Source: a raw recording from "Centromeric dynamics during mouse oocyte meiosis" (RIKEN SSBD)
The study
Confocal time-lapses of mouse oocytes in meiosis, on SUMO, PIAS ligases (SUMO E3 ligases), Sgo2 and PP2A at centromeres, and on centromeric cohesion. Sgo2 and PP2A are known as protectors of that cohesion.

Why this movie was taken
It is one of several recordings of oocytes expressing mNeonGreen-PIAS1-CENP-C, filed beside oocytes expressing mNeonGreen-CENP-C, which look like the comparison group. CENP-C is a centromere protein, so the fusion is presumably meant to bring PIAS1 to centromeres; the record does not state this. Green is the fusion; magenta is H2B-mCherry (chromosomes). There is one fluorescence panel, a maximum projection of 10 planes 2.7 µm apart, so depth is lost and separate objects can overlap. The field is 30 µm (0.068 µm per pixel). There are 44 frames about 20.1 min apart, from 0 to 862.4 min, but 23 are missing and black. The meiotic stage at the first frame is not recorded. Whole-field jumps are probably microscope re-centring. Contrast is fixed per channel for this movie alone; images are smoothed (gamma 0.8) and bleaching is uncorrected. No transmitted-light view or drug treatment is given.
Question the movie was meant to answer (inferred): in an oocyte expressing PIAS1 fused to CENP-C, how do the chromosomes and the green signal behave over time in meiosis?

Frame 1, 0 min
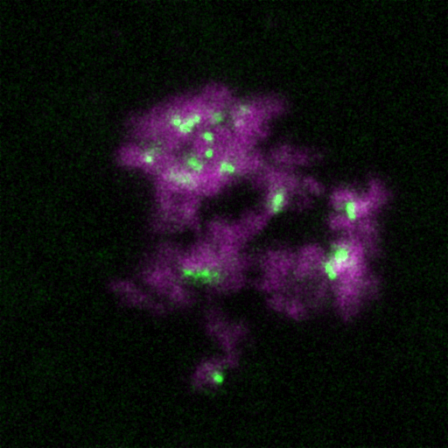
This is a mouse oocyte in meiosis, seen through its chromosomes (H2B-mCherry) and mNeonGreen-PIAS1-CENP-C. Mouse oocytes enter meiosis I with 20 bivalents, pairs of homologues joined by crossovers and by cohesin along their arms. Each homologue has its centromere near one end, where kinetochores attach spindle microtubules. Normally, separase cuts arm cohesin at anaphase I and homologues part, while Sgo2 and PP2A shield centromeric cohesin so that sister chromatids stay paired until meiosis II. The fusion presumably concentrates a SUMO ligase at centromeres, testing whether extra SUMOylation there disturbs cohesion or its protection. This movie can show chromosome behaviour, but not SUMO, Sgo2 or PP2A.

The oocyte appears to be in late prophase I or close to nuclear envelope breakdown. Its chromatin forms loose, cloudy masses joined by thin bridges across about 20 µm, roughly the size of an oocyte nucleus, with no separate compact bivalents and no metaphase plate. The fusion already sits in compact foci on chromatin, as expected of a centromere protein. Far fewer than 40 foci can be resolved, and several form clumps or short rows, so centromeres are probably clustered, although projection also merges them. Many lie in the largest chromatin mass, perhaps around a nucleolus, which is unlabelled here.

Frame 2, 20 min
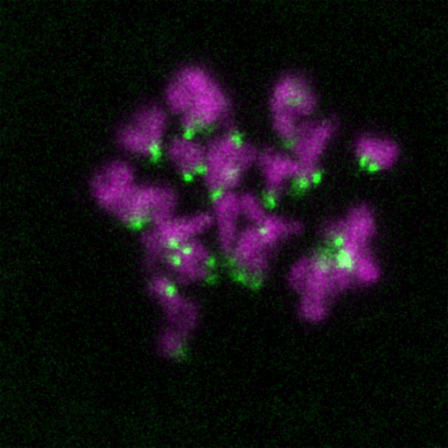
The oocyte has condensed its chromatin into individual chromosomes and has probably just broken down its nuclear envelope, entering early prometaphase I. The cloudy, bridged H2B masses have become compact, brighter bodies with dark gaps between them. Some are probably single bivalents, while others, such as the branched cluster at one side, must still be several touching or overlapping ones. Condensin and Cdk1 activity normally drive this compaction, but neither is visible here.

The centromere clusters have also dispersed: the fusion's foci are now spread among the chromosomes, often at their edges or ends, as expected for mouse centromeres. On several outlying chromosomes they face the middle of the group. This could mean that kinetochores are already engaging microtubules of a forming central spindle, which is unlabelled. The chromosomes still span roughly 20 µm without a plate, so they have not congressed. Paired foci cannot be assigned to sisters or homologues in projection, so cohesion cannot be judged yet.

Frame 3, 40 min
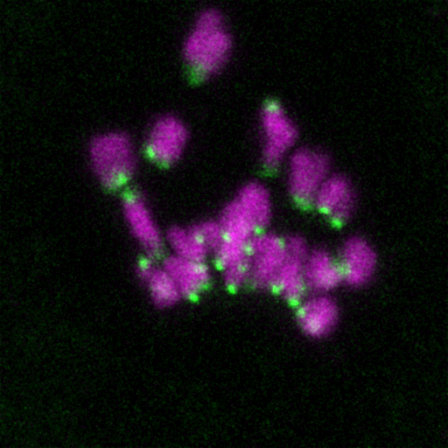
The oocyte is moving through prometaphase I: its chromosomes have compacted further and are being rearranged, probably by microtubules of the growing, unlabelled spindle. H2B now marks smoother, better-separated bodies, many of them probably single bivalents. About half have gathered into a crowded band, while the others form an arc around a chromatin-free space that the early spindle may occupy. One chromosome lies about 15 µm from the middle of the band, with roughly 8 µm of clear space to the nearest part of it, so congression is incomplete.

Several outlying chromosomes carry their fusion foci on the side facing this space, often as a pair at one end. If these are bivalents, both homologous centromeres face the same way and are not yet bi-oriented. In contrast, two slender chromosomes, each about 4–5 µm long, have foci at opposite ends. They are probably bivalents whose homologous kinetochores are being pulled apart, with crossovers and arm cohesion still holding them together. The fusion stays confined to centromeres, and no premature separation can be identified.

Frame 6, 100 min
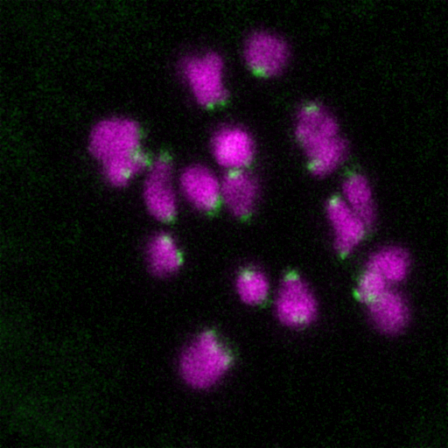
The oocyte is still in prometaphase I, and its chromosomes have spread apart rather than formed a plate. The crowded band has gone: compact bodies now form an irregular ring, about 20–24 µm across, with a few near its centre. In other mouse oocyte studies, early spindle microtubules form a ball and chromosomes move to its surface before congressing. That could explain this layout, although the spindle is unlabelled and a rotated view could also have opened up the band.

Most outer chromosomes still carry their fusion foci on the side facing the interior, which fits kinetochores engaging a central microtubule mass. More elongated chromosomes now have foci at opposite ends, about 3–4 µm apart, so some bivalents are probably being stretched towards bi-orientation. I can distinguish roughly 16–20 bodies, close to the 20 bivalents expected, so homologues mostly appear joined and no widespread loss of arm cohesion is evident. The fusion stays centromeric but dimmer, possibly from bleaching or depth, so its loss cannot be inferred.

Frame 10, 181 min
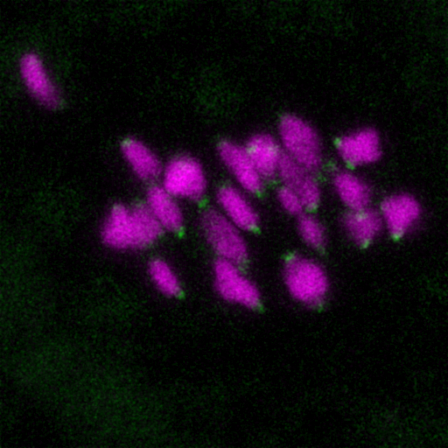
The oocyte is probably building a bipolar meiosis I spindle and bringing its bivalents under tension, moving from an open prometaphase ring towards a plate. The chromosomes have gathered into a loose band about 21 µm wide and 13 µm deep, and many are now slender and nearly parallel, across the band's length. Several have fusion foci at both tips, one often fainter, as expected if homologous kinetochores are pulled towards opposite poles. Their shared axis probably marks the unlabelled spindle axis.

Alignment is incomplete: a few rounder chromosomes still show foci on one side, and one slender chromosome lies about 9 µm from its nearest neighbour, displaced along the presumed spindle axis. Its faint visible focus faces the group. It could be a bivalent yet to congress or a single homologue; projection cannot tell. I can distinguish about 18–20 bodies, so most homologues still appear joined, and widespread cohesion loss remains unlikely. The fusion stays centromeric.

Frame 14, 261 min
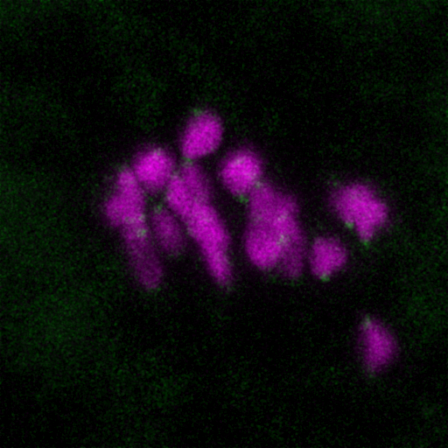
The oocyte remains in late prometaphase I, about four hours after its chromosomes became compact, and has still not made a metaphase plate. The main group has drawn into a more crowded, uneven band, about 19 by 12 µm, but the orderly parallel array has partly gone: rounded bodies sit beside long ones running across the band. Spindle rotation or continuing error correction, as kinetochores release and recapture microtubules, could explain this.

The earlier outlier is no longer apart, and one chromosome now lies beyond the opposite side of the band. They could be the same chromosome, but 80 minutes is too long to trace identity. The present outlier has a focus at one tip and perhaps a fainter one at the other, which would fit a bivalent.

I distinguish only about 10–13 bodies, probably because several overlap; one 7–8 µm column could be two end to end. Fusion foci are fewer and fainter, so cohesion is harder to judge, but no two sets are separating, which argues against anaphase.

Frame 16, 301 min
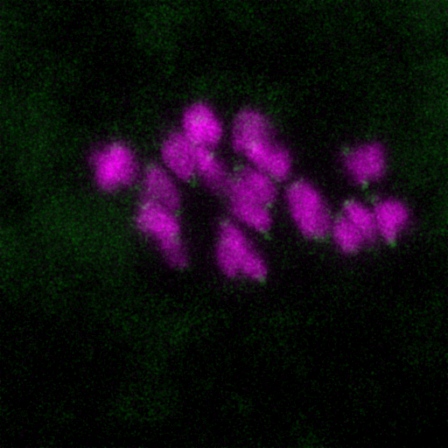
The oocyte is still in prometaphase I. Its spindle appears able to bring in stray chromosomes, but it is not holding them in a tight plate. The chromosome that lay about 7 µm from its nearest neighbour was no longer apart within 20 minutes, and the near end of the band gained bodies, so it probably congressed. Leaving the imaged volume is the alternative.

The band first closed up, then loosened again. It now spans about 21 by 12 µm, with gaps between chromosomes and staggered positions. Many longer bodies share one oblique axis, and at least one has faint fusion foci at both tips, which fits bi-orientation. A rounder chromosome at the edge instead has foci on neighbouring sides, so its attachment is uncertain. Continuing error correction could explain this mixture, as could a tilted spindle in projection.

I distinguish roughly 12–15 bodies, several overlapping. No two sets are parting, so anaphase has not begun. The weak foci cannot reveal smaller cohesion defects.

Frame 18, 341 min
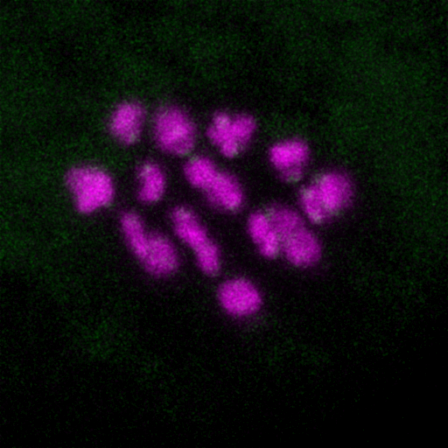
The oocyte is still in prometaphase I, and its chromosomes look less aligned than 40 minutes ago. Its loose band has opened into an irregular array about 19 by 15 µm, with wide gaps between chromosomes. Two chromosomes, each about 5 µm long, lie parallel to each other. One has a fusion focus at one tip and the other has a faint one, so they are probably bivalents under tension. If their axis marks the spindle axis, chromosomes are scattered along it as well as across it. Unstable kinetochore attachments or a poorly focused spindle could do this. So could a spindle turning out of the image plane, since most other bodies now look short and round, although the two long ones show that it is not yet end-on.

Several rounder chromosomes along one edge carry faint foci on the side facing the group, as in the earlier ring, so they may not be bi-oriented. One small body, under 3 µm long, could be a small bivalent, one seen at an angle, or a single homologue. I distinguish about 13–15 bodies, some overlapping. That gives no sign of widespread homologue separation, and no two sets are parting, so anaphase has not begun.

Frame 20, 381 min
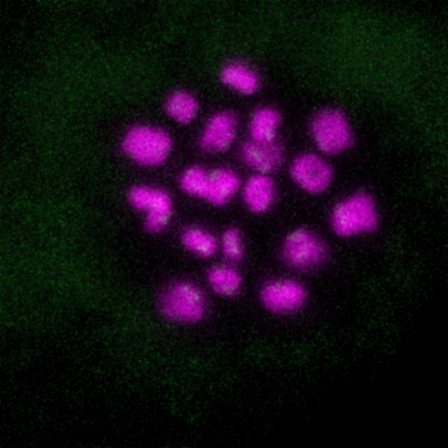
The oocyte is probably still in meiosis I, and its spindle may have turned so that we now look along its axis. The slender bodies about 5 µm long have gone: most chromosomes are now rounded or oval, about 2–3 µm across, and spread over a roughly circular area about 17–18 µm wide. Stretched bivalents viewed end-on would look short like this, and several faint fusion foci lie within the bodies rather than at their edges, which fits. The alternative is that bivalents lost tension and scattered as attachments or the spindle failed; projection cannot separate the two.

About 18–20 bodies are now distinguishable, near the 20 bivalents expected, so widespread homologue separation remains unlikely. The smallest, about 2.3 by 1.3 µm, could be a single homologue. No two sets are visible, though separation along the line of sight could be hidden.

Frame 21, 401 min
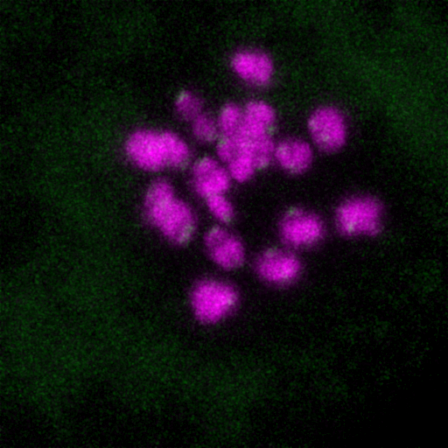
The oocyte is still in meiosis I without a tight plate, and its chromosomes have moved unevenly. Several have bunched into an overlapping cluster about 4 by 5.5 µm, while about ten others remain spread around it, leaving a chromatin-free space to one side. The whole array still spans about 17–19 µm.

A few bodies on one side are now longer and share an oblique axis, some with a fusion focus at a tip. This could mean that a spindle seen nearly end-on has tilted, exposing the length of stretched bivalents. However, several rounder chromosomes carry foci on the side facing the interior, as in the earlier prometaphase ring. That makes a purely end-on plate less convincing and leaves unstable attachments or incomplete bi-orientation as real alternatives.

I distinguish about 15–18 bodies. The small possible single homologue is no longer separate, so its identity is unresolved. No two sets are parting, so anaphase is not evident.

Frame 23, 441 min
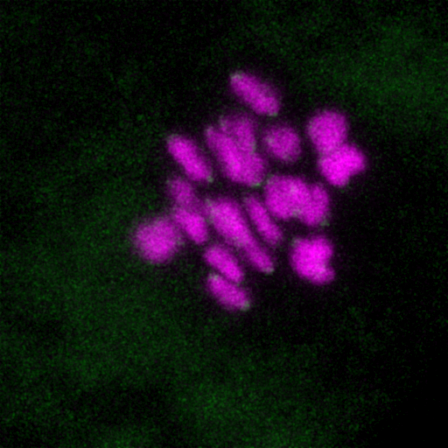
The oocyte has brought many of its bivalents back under visible tension along a shared axis, but is still in meiosis I without a tight plate. Several chromosomes are again slender, about 3.5–4.5 µm long and nearly parallel. At least three carry faint fusion foci at both tips, the pattern expected when homologous kinetochores pull towards opposite poles while crossovers and arm cohesion still resist. The spindle probably swung towards the image plane, exposing stretched bivalents, though renewed bi-orientation would look similar. Their return weakens the 381 min alternative of lasting spindle failure.

Alignment remains poor: these bivalents are staggered, and the array is about 15 µm deep along their shared axis and 16 µm across it. Rounder bodies, mostly towards one side, may be tilted or not bi-oriented. A body nearly 7 µm long is probably two overlapping chromosomes.

I distinguish about 16–20 bodies, again arguing against widespread homologue separation. No two sets are parting, so anaphase I is not evident about seven hours after chromosome compaction.

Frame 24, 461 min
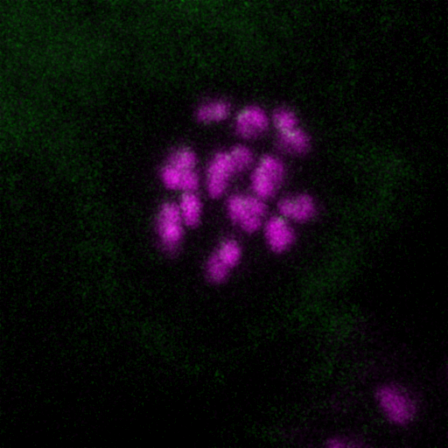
The oocyte has probably entered anaphase I since the last frame, with homologues parting as separase cuts arm cohesin. Its long, parallel bivalents have been replaced by a smaller group of shorter chromosomes, about 11 by 13 µm. Two more bodies, one cut by the field edge, now lie roughly 14 µm beyond the group's nearest member. They lie along the axis the stretched bivalents shared, so they probably belong to a second set mostly outside the view. Chromosomes left behind, or loss of part of the group from the imaged depth, remain possible.

Several chromosomes in the main group look two-lobed or V-shaped, and in at least two or three pairs a faint fusion focus sits at the junction. Dyads would look like this: sister arms splay once arm cohesion is gone, while protected centromeric cohesin holds sisters together. Touching neighbours could mimic it. I distinguish about 13–17 bodies or lobes, so neither a complete, equal division nor intact centromeric cohesion throughout can be confirmed.

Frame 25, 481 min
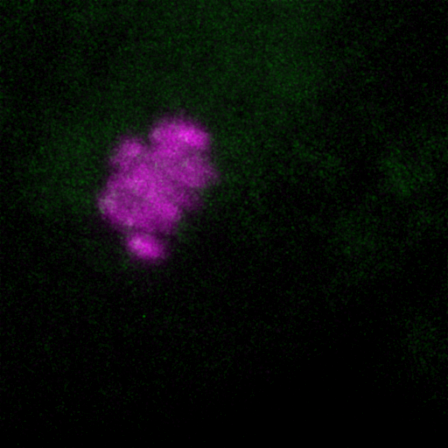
The oocyte has probably passed into late anaphase or telophase I, with its chromosomes drawing together into one mass within 20 minutes. The separate bodies spread over about 11 by 13 µm have become a lobed clump about 7–9 µm across, whose H2B borders mostly merge. In other dividing cells, falling Cdk1 activity and changes at chromosome surfaces promote such clustering during exit; the same probably applies here, though a rotated, end-on or overlapping view could exaggerate it.

The two outlying bodies are no longer visible. If they belonged to a second set, that set has probably moved farther away or out of the imaged volume. They could instead have rejoined the group, so polar body extrusion is not shown, nor whether this mass is the egg's set.

One oval body, about 2.5 µm long, sits at the clump's edge with a faint fusion signal. It could be a dyad or a single chromatid. Individual chromosomes can no longer be counted, so sister cohesion cannot be judged.

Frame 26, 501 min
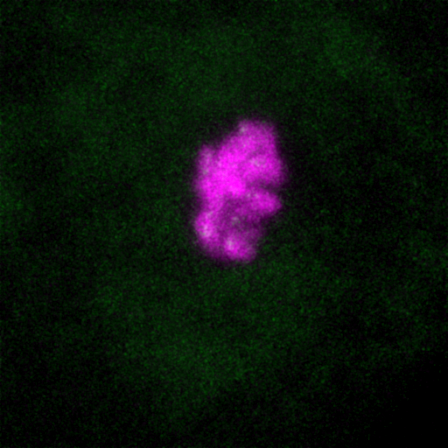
The oocyte has kept its chromosomes gathered in one clump and appears to be between the meiotic divisions. The mass is now narrower, about 6 by 10 µm, and its H2B signal is brighter. This could reflect tighter packing, but a turn of the mass or better focus would do the same. The oval body at its edge is no longer separate, so it probably joined or now overlaps the clump, which argues against its having been permanently left behind.

The chromatin remains dense and lobed, with clefts on one side and no smooth nuclear outline. That fits what is known of mouse oocytes, which go from meiosis I to II without rebuilding an interphase nucleus.

The fusion is again visible as roughly six to eight faint foci scattered through the mass, so some remains at centromeres. They are too few and too blended to tell paired sisters from single chromatids. No second chromosome set is in view, so polar body extrusion remains unproven.

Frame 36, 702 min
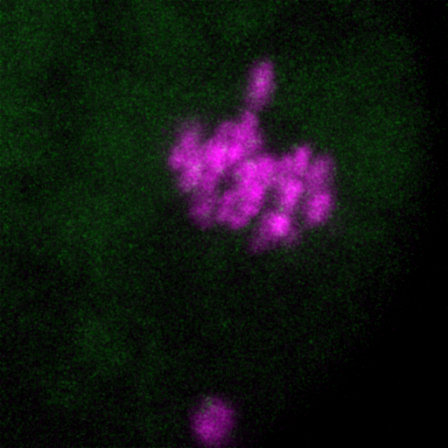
The oocyte has probably moved into meiosis II and is aligning dyads on a new, unlabelled spindle. By 521 min the clump had already begun to loosen, widening to about 7.5 by 11.5 µm while about ten faint fusion foci stayed on it. Over the next three hours, which were not recorded, it reopened into compact, separable chromosomes forming an uneven band about 11 µm long. Many bodies, roughly 2–4 µm long, share an oblique axis across it, as expected if microtubules have oriented them. No nucleus appears in any available frame, which supports the earlier reading of the clump as the interval between divisions.

Alignment is incomplete. One 3 µm chromosome projects from the band, joined by a narrow neck of H2B that could be contact or overlap. A rounded body, about 3 µm across, lies roughly 10 µm away with a faint fusion focus on the side facing the band. It could be a stray dyad, separated chromatids or polar-body chromatin.

I distinguish only about 12–15 bodies, and the remaining fusion foci are too weak to pair. Weakened sister cohesion could explain the strays, but so could poor attachment. No two equal sets are parting, so anaphase II is not evident.

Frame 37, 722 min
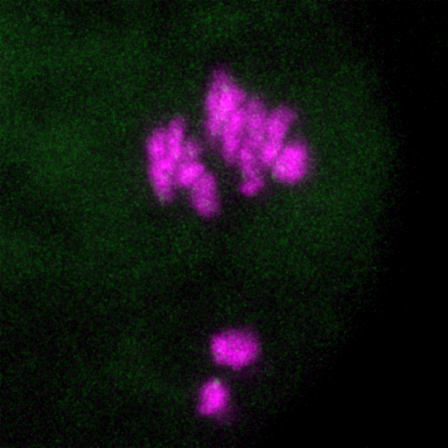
The oocyte has brought most of its chromosomes into clearer parallel alignment, but a congression defect has become plainer. Many in the band are now slender bodies, roughly 4–5 µm long, as expected under spindle tension. The one projecting from the band no longer stands out, so it has probably aligned or now overlaps others.

The band has opened into two staggered groups. Because the gap runs along the chromosomes' shared axis, it looks like a split in the plate. Anaphase would instead part sets along that axis.

Two bodies, about 2–3.5 µm across, now lie beyond the band, where one lay before. The nearer is roughly 7 µm away; both are displaced along the presumed spindle axis. Together they carry about three times the H2B signal of the earlier single body, so division of that body alone is unlikely, unless it lay partly outside the imaged depth. One of them more likely left the band or entered the imaged volume. They could be dyads, chromatids or polar-body chromatin; weak fusion foci cannot settle it.

The slender bodies in the band also resemble stretched bivalents. However, all the chromosomes in view carry only about two-thirds of the H2B signal present at 441 min, which fits one set of dyads better than 20 bivalents, although overlap hides some signal.

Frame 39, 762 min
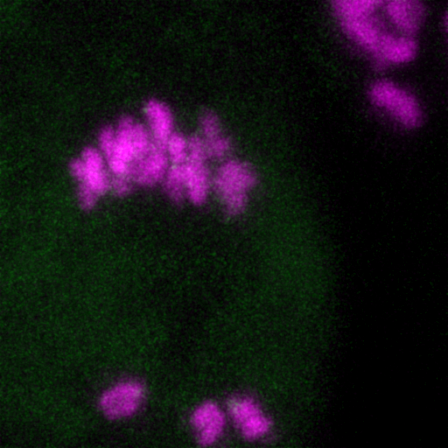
The oocyte now shows a second chromosome set, which makes completed meiosis I and the present meiosis II stage much more likely. This lobed mass, with one separate 3–4 µm body beside it, lies about 10 µm from the band and beyond the edge of the cytoplasmic fusion haze. It is therefore probably polar-body chromatin, brought into view by a shift of the field. No membrane is visible, and the mass is too cut off to count chromosomes.

In the egg, the split has closed: the chromosomes form one uneven, curved band about 12.5 by 7 µm. A wedge about 10–12 µm long, in which the fusion haze falls to roughly half, runs from the band towards the strays. It is probably one half of the unlabelled spindle excluding cytoplasm. Three bodies, each about 2.5–3.5 µm long, lie around its far end, roughly 12 µm from the band and on the side away from the polar body. This favours chromosomes held near a spindle pole, and their position within fusion-containing cytoplasm weakens a polar-body origin.

The three carry only about a quarter more H2B signal than the two strays seen before, so the third was probably hidden in the larger of them. Each also carries at least a twentieth of the egg's H2B signal, which fits whole dyads better than single chromatids, although overlap in the band hides some signal. Two have faint fusion foci, but neither shows resolved sisters, so failed centromeric cohesion is not excluded.

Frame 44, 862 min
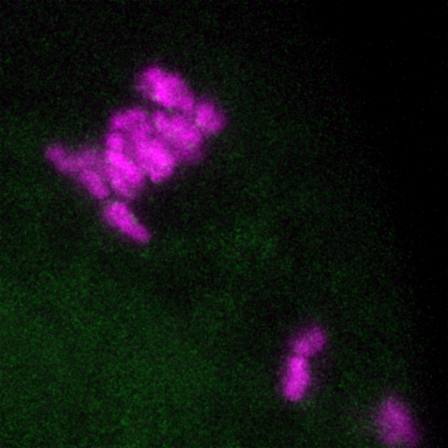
The oocyte ends the recording probably still in meiosis II, with an uneven plate and the congression defect unresolved. Its band opened into a loose cluster at 802 min, then became a more oblique, overlapping array about 13 by 8 µm. Several slender chromosomes share an axis, which fits spindle tension, but two or three project from one end. About eight faint fusion foci remain on the array. No equal sets are parting; mouse eggs normally wait at metaphase II for fertilisation.

Between 802 and 862 min the band turned by about 35°, and the polar-body set left the view, as expected if the whole spindle or egg rotated. The strays ended along the chromosomes' new shared axis, which favours chromosomes held near a spindle pole. They appeared as one lobed body and one slender one at 802 min, about 11–12 µm from the band. By 862 min two lobes were joined end to end, about 5 µm long overall and still about 12 µm away, while the other body lay about 19 µm away near the egg's edge. The joined pair carries the same H2B signal as the earlier lobed body, so it is probably that body drawn out. It could be a dyad stretched at its centromeres, two touching dyads or two chromatids; the fusion is too faint to tell. The outermost body still lies within the egg's fusion haze and away from where the polar-body set was last seen, so a polar-body origin is unlikely. Failed centromeric cohesion remains possible, but unproven.

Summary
In meiosis I, arm cohesin and crossovers hold homologues together until anaphase. Protected centromeric cohesin should then keep sisters paired through metaphase II. This oocyte began with diffuse chromatin and bright centromeric clusters of the fusion (0 min), and had compacted its chromosomes by 20 min. During prometaphase I the chromosomes formed an open ring (100 min), then a loose band of partly stretched, probably bi-oriented bivalents (181 min). Apparent congression and tension came and went without a tight plate (261–441 min), although spindle rotation complicates this reading. Homologues probably parted between 441 and 461 min, about seven hours after compaction: the H2B signal of the main group fell to a little under half, as one of two sets would carry. The chromosomes clumped without rebuilding a visible nucleus (481–501 min), began to loosen by 521 min, and had reopened into a meiosis II band by 702 min. A probable polar-body set (762 and 802 min) supports completed meiosis I. At the end, the oocyte still had an uneven plate, with a joined pair of stray lobes about 12 µm away and another stray about 19 µm away (862 min). No anaphase II was seen.

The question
The movie answers this partly. The chromosomes aligned loosely but probably completed meiosis I (441–501 and 762 min), then entered meiosis II with stray bodies (702–862 min). The fusion marked centromeres brightly at 0 min and faintly by 181 min. About eight to ten foci could still be found at 501–521 min, and a similar number of very faint ones at 862 min. Counts near 20 before anaphase argue against widespread early homologue separation. Whether sisters separated prematurely is unresolved: projection, missing frames and weak foci prevent pairing or counting. Two other oocytes with this fusion also divided, at about 400–440 and 420–480 min. Two CENP-C oocytes kept full sets of bivalents to 822 and 873 min, and one also had a loose array about 15 by 13 µm at 441 min. Loose alignment in meiosis I therefore cannot be put down to PIAS1, and so few oocytes cannot explain the difference in division. SUMO, Sgo2 and PP2A were not seen.

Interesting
First, the stray bodies of meiosis II stay displaced along the presumed spindle axis (722–862 min), beyond a haze-poor wedge that is probably half the spindle (762 min). They could be dyads held near a pole or chromatids freed by lost centromeric cohesion. Their H2B signal at 762 min, at least a twentieth of the egg's total each, favours dyads, but overlap in the band makes this only moderately sure. Chromosome spreads with centromere counts, plus labelled tubulin and membrane, would decide.

Second, anaphase I probably began within 20 minutes of an array still about 15 µm deep along its axis (441–461 min). The spindle checkpoint may have tolerated misaligned bivalents; the first meiotic division of oocytes is known to proceed despite a few (PMC3898714). I am moderately sure, since a tilted plate could mislead. Imaging Mad2 and securin with tubulin in three dimensions would test it.

Third, centromeric fusion fades to about a fifth while a cytoplasmic haze grows three- to fourfold (0, 181, 441 and 862 min). Two other oocytes with this fusion did the same, whereas two CENP-C oocytes kept bright foci and little haze. Bleaching alone is therefore an unlikely cause; release from centromeres, continued synthesis, or both could explain it. Confidence is moderate, because field, depth and contrast differ between recordings. Photobleaching recovery and unilluminated, fixed oocytes would help.

